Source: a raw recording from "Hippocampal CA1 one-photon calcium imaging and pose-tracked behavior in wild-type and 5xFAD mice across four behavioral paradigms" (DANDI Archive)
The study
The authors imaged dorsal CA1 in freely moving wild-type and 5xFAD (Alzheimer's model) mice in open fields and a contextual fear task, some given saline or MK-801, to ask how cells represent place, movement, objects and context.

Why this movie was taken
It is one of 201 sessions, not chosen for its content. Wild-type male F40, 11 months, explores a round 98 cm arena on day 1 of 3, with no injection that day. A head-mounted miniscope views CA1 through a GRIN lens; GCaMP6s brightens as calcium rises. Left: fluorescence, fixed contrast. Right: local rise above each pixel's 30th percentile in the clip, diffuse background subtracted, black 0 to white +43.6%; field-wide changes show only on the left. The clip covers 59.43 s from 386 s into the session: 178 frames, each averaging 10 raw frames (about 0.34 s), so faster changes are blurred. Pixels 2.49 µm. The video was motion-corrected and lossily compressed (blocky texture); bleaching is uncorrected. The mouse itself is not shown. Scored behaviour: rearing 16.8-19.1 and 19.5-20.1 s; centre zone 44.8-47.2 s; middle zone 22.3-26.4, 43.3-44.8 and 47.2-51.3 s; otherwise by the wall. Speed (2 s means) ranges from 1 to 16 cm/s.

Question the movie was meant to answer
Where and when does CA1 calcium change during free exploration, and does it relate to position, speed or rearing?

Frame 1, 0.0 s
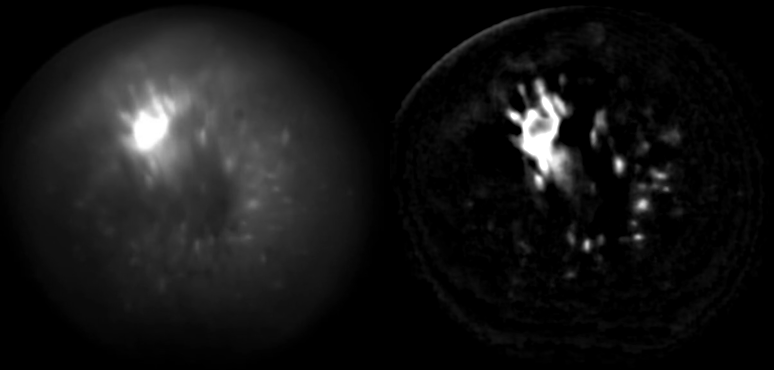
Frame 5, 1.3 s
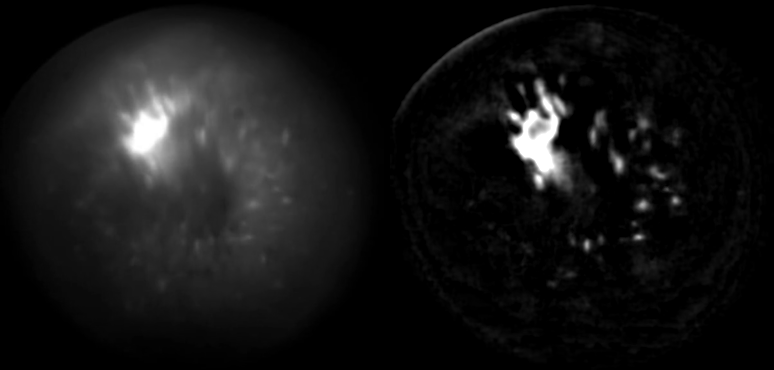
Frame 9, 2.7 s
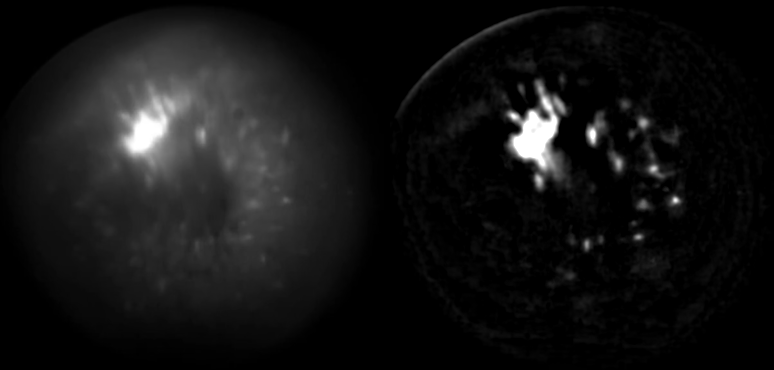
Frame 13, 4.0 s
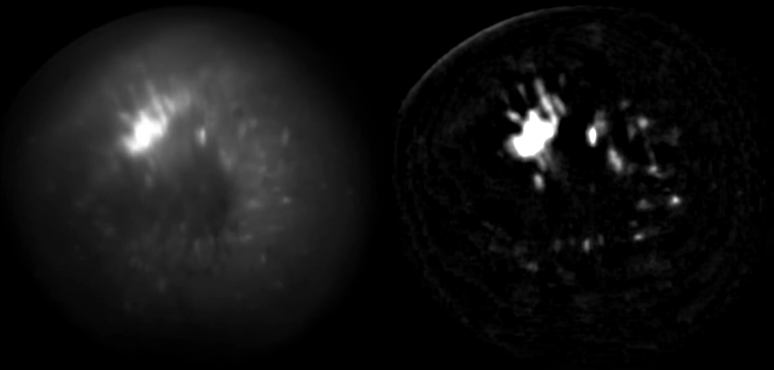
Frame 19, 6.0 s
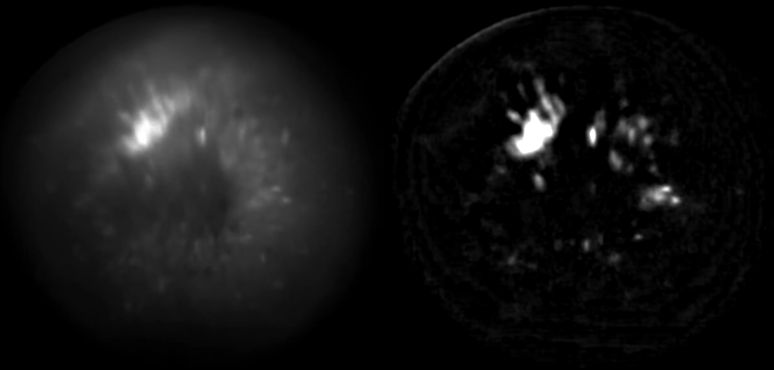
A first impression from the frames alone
Positions of the patch's branches light up again later as separate cells, so the patch was probably a cluster of neurons that stay excitable. Seen: at 31.6-37.3 s several elongated spots appear inside the old footprint. By eye, at least two (a small one on the outer side and one at the upper end that later trails a thin tail) sit close to branches visible at 0.0-5.0 s. They now rise and fall on their own: the outer one is visible at 31.6-32.2 s and weak by 35.6 s, while the upper one builds to 36.6 s and remains to 40.6 s. Inference: many branches are individual cells stretched by the lens rather than processes of one glowing cell. They were active together during the patch event and then separately, which argues against permanently calcium-loaded or dying cells. The earlier notes left this open. Position matches are visual, not measured.

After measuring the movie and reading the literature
Three branches of a glowing patch re-light separately
A hand-shaped patch of mouse hippocampus glowed intensely as the clip began, and about half a minute later three of its nine finger-like branches clearly brightened again, at different times, which suggests that these three are separate cells that could still respond; two more branches may do the same and four did not.

Missing tests first. Source extraction over the whole session, the patch's onset, and an independent cell marker were not available. An automatic count at 10 um tolerance is only borderline above chance.

At the start, one part of CA1 is extremely bright, with finger-like branches; the area above +40% is 4413 pixels. Were the fingers separate cells, and could they still respond?

Of nine unclipped fingers, three have a late onset within 10 um between 28 and 42 s: lower at 29.9, 32.2 and 37.9 s, outer at 29.5 s, upper tip at 33.9 s. Two more lie 11 um away. Four have none. On all ten maxima tested, chance predicts about one match (p 0.018 by rotation, 0.057 by shift); at 5 pixels five match against 1.3-1.5 (shift p 0.009). A crude count found no excess. Chosen footprints overlap the early map strongly, but those nulls are biased by filtering. In unfiltered images the lower, outer and tip sites are brighter than their sideways neighbours at the start; inner-upper and middle-upper sites are not.

The three re-light separately: in 28-45 s their frame-to-frame changes correlate at -0.23 to 0.12, and peaks come at 32.5, 29.9 and 36.6 s. Half-decays are 2.7-8.7 s; three outside cells gave 3.7-5.4 s. The best reading is that these three are individual neurons still able to produce transients. Identity is inferred. The claim does not extend to the clipped core or to the four fingers that stayed dark.

Could processing produce this? Ten-frame averaging blurs fast events but cannot create staggered onsets. The right panel clips and uses a within-clip baseline, so timing was taken from the left panel. Two-dimensional projection can place different cells over one another, and that is the main remaining rival. Lossy compression is unlikely to make repeated cell-sized rises. Shift is at most 0.3 pixel and sharpness barely changes at the onsets. The one-minute excerpt hides the event's start and any recurrence.

None of five other clips shows such a patch; the same mouse's other session shows separate elongated cells there. The nearest paper opened, on virus-linked Ca2+ microwaves in CA1 (PMC11265795), has events of similar width and did not evaluate effects on physiological activity. Whether this was one is untested; a local burst fits too. The record as read does not mention it, and no paper was found. Overlapping cells in a bright one-photon patch are ordinary; what is left is three candidate cells re-lighting after one unusual event in one mouse.

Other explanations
1. Different cells overlying the old branches in dense tissue. For: about 1 of 10 matches expected by chance, offsets of 3-5 px. Against: lower finger at 0-1 px with shape r 0.91. About 15% for the three as a group; about 50% for inner-upper and middle-upper.
2. Static shading lit by scattered glow. Against: lower, outer and tip exceed sideways neighbours in unfiltered log ratio (0.82 vs at most 0.70; 0.55 vs 0.49; 0.46 vs 0.33). For: inner-upper and middle-upper fail this. About 5% for the three.
3. One giant cell or processes. Against: separate late onsets. Middle-upper and rim may be one unit (difference correlation 0.65). About 5%.
4. Focus or motion. Against: shift at most 0.3 px; sharpness changes little across the onsets (0.0101 to 0.0102 at 29.5 s; 0.0109 to 0.0105 at 33.6 s; sd 0.0006). Local axial shift is not excluded. About 3%.
5. Permanently loaded or dying cells: against for three fingers, open for the core and four fingers that never re-lit.

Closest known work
PMC11265795 (opened), nearest: AAV-synapsin GCaMP causes confined Ca2+ microwaves in CA1, 200-300 um wide, 5-25 um/s. Same: AAV GCaMP6s, confined patch of about 190-230 um equivalent diameter (from a check areas, glow included), non-uniform peak times. Different: CAG promoter, one-photon, onset unseen, one event. It did not evaluate effects on physiological activity; what is left as new is three candidate cells in one event re-lighting within about 30-37 s.

PMC4770289 (opened): CA1 miniscope calcium wave after kainic acid, about 31 s; single-cell analysis covers periods before the wave. Different drug and scale.
PMC12933062 (passages opened): no anatomical clustering of CA1 place cells; cites earlier reports of clusters.
PMC5871355 (CNMF-E; search abstract only): overlapping cells on large background are a known one-photon problem.

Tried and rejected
Crude weak-maxima count: no excess. Joint footprint nulls gave zero null draws above observed, but footprints were hand-chosen and filtering biases the null, so they are not relied on. Individually only tip, lower and lower-far passed p<0.05 there; in log ratio lower was 0.050 and outer 0.225. My earlier 'at least five' was cut to three firm plus two possible, and the 10 s return of the outer finger was dropped as possibly a neighbour. Early-fade correlations of 0.86-0.98 are dominated by shared decay and glow, so they do not prove co-firing. Spread speed is inconsistent (about 6 um/s clipped centroid; about 70 um/s between lower and south-west peaks), so not claimed. A check failed on a print error; rerun as a check.

